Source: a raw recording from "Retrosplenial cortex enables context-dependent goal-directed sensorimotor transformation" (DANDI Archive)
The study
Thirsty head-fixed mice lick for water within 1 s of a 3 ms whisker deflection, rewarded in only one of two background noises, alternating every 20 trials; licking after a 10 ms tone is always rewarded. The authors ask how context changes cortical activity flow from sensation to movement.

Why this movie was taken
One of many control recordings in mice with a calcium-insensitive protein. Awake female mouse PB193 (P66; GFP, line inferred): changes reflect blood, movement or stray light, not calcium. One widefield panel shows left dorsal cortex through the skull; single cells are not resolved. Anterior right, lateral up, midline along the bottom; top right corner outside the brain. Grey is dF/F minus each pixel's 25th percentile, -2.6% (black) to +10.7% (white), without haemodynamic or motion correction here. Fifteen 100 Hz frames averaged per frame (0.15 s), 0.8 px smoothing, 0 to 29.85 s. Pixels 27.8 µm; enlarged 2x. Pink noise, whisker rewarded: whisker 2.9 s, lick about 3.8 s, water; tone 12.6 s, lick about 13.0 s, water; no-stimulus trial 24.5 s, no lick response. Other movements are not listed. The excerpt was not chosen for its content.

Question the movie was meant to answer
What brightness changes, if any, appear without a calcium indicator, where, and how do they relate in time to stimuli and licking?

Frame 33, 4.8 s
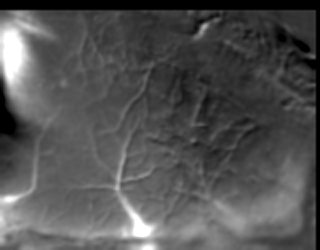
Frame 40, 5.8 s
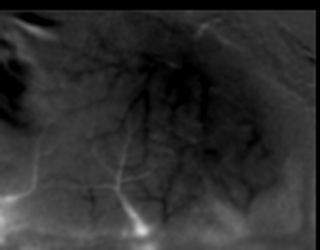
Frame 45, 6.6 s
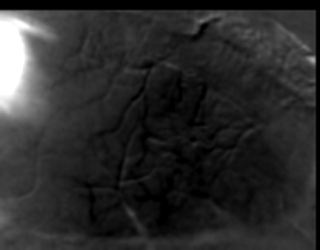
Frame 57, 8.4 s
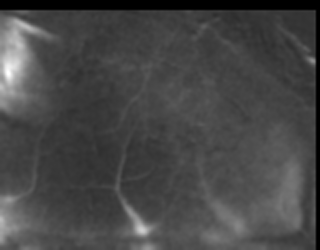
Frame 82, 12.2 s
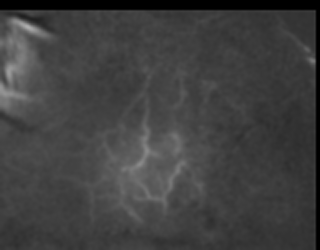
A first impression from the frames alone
Arteriolar tone changes laterally before medially, for dilation and for recovery. Seen in frames: in three cycles a dark tree with its core in the same lateral place comes first (5.1 to 5.8, 14.4 to 15.3, 21.3 to 22.1 s), and medial branches darken later. Medial darkness outlasts the lateral at 7.7 and 16.2 s. The order also holds for brightening after 16.4 s and for lateral dimming while medial branches stay bright at 12.2 and 26.7 s. Inference: tone may spread along the arterial tree from middle cerebral branches, or lateral face areas may be recruited before medial areas. A fixed delay in both directions would favour a vascular property over an activity order.

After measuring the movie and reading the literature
Midline vessels often relax later than lateral ones
In one control mouse, surface vessels toward the side and the midline of the cortex widen at about the same time in bouts of movement, although brightness alone suggests the side goes first, and the midline vessels usually, but not always, relax later.

Limits first: cause is untested, since there is no calcium, face video or registered raw data, and the vessel measurements cover five events in one mouse.

In a mouse with a calcium-insensitive protein, darkening is read as more absorbing blood (PMC12119086). The main movie has three darkening cycles after movement, two of them following licks. The reader's pattern is visible: a lateral tree darkens first, medial branches later, and medial branches twice stay dark alone. Raw brightness gives lateral-first darkening in 3 of 3 cycles, by 0.73, 1.11 and 0.26 s.

Much of that dilation order comes from light. Medial cortex brightens far more than lateral cortex in movement, and subtracting a midline reference shortens the lag, to near zero or reversed in cycle 3. When each vessel is compared with its own flanks, medial minus lateral dilation lies between -0.26 and +0.20 s, and is clearly lateral-first in 1 of 5 events. Against this, including a biased anterior-lateral box gives +0.1 to +0.44 s in the main cycles. The smaller lags are near the 0.15 s sampling.

Recovery is the better part. Medial vessels relax later in 4 of 5 events, or 3 of 4 after dropping a clipped one, by 0.43-1.16 s, beyond a zero-delay null. Cycle 3 reverses by 0.24-0.33 s. Also against it: raw-brightness recovery lags are only 0-0.3 s, a synthetic zero-delay movie gave 0.3 s, and in cycle 1 one lateral segment recovers with the medial group by fixed darkness. In its favour, low-movement frames 48 and 109 show the medial tree alone still dark.

A fixed vascular delay would be equal in both directions and grow along the branch. It does neither: four segments over about 1.5 mm show no monotonic lag, dilation and recovery lags differ, and the sign changes. By fixed darkness the most distal segment does trail the proximal one in the main cycles, by 0.05-0.51 s. Regional recruitment is the better guess: in cycles 1 and 2 the focus lies near tongue/jaw cortex and lateral-posterior cortex is also late. That focus is weak in cycle 3 and the other session, and later movement could prolong medial dilation.

Other animals show little dilation lag in most events; their vessel recovery was not measured. The source passages read do not report this. Regionally heterogeneous GFP signals, midline brightening and retrograde pial dilation are in print.

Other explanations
1. Fixed-delay conduction along the tree (about 10%). Test run: branch C-D-E-F, path about 1.5 mm if 27.8 µm is the native pixel. Half-falls 4.94, 4.82, 4.52, 4.76; 14.37, 14.31, 13.92, 14.50; 20.93, 20.87, 20.80, 20.69 s. Against: no monotonic lag, unequal dilation and recovery lags, reversed sign in cycle 3. For: by fixed darkness F trails C in 3 of 3 main cycles (0.09, 0.51, 0.05 s), and recovery is proximal first in cycles 1 and 2. The scaling test has only four segments, not registered data.
2. Entirely optical or motion artefact (about 15%). For: light gradient, embossed edges, B/G bias, clipping. Against: medial tree dark and lateral recovered in low-movement frames 48 and 109; lag exceeds the null.
3. Later movement re-dilating medial vessels (about 15%). Texture bursts at 7.5, 8.4, 16.7 s and a double minimum in D at 5.5 and 7.3 s. Not testable without behaviour video.

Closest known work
Nearest opened: PMC12119086 (passages): GFP signals from haemodynamic occlusion, heterogeneous across cortical regions and behaviour, with licking and chewing named as drivers of brain movement. Same: cause and regional heterogeneity. Different: V1/ACC, no lateral-medial arteriole order. Left as new: only the later medial recovery after similar dilation, in one mouse.
PMC7481125 (passages): pial dilation travels retrogradely at 1.15 mm/s in awake mice. Different: stimulus-evoked, direct diameter, and a steady delay not seen here.
PMC8285666 (passages): positive intrinsic signals at midline and frontal areas in tdTomato mice in a whisker-lick task; resembles the medial brightening. No vessel order.
PMC3556776 (passages): awake-rat haemodynamics; returned passages give no arterial order.
PMC11023696 (not opened, abstract): vessel shadows in autofluorescence read vasomotion.

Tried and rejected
Whole-trace cross-correlation (0.83 s main, 0.02-0.15 s elsewhere): mixes light and blood. Template regression with a movement pattern: same mixed dilation order. Boxes B and G at dilation: biased early in the zero-delay control. Half-recovery of clipped boxes rejected. An earlier statement that distal segments dilate with or before proximal ones was narrowed: it holds for half-fall, not for fixed darkness. Processing: 15-frame averaging (0.15 s) and 0.8 px smoothing cannot make a 0.4-1.2 s recovery lag but blur dilation lags below about 0.15 s; percentile subtraction shifts the zero level of each pixel, so fixed-darkness times depend on it; black clipping can create false early recovery; the 30 s excerpt limits events to five; no registration leaves displacement edges.

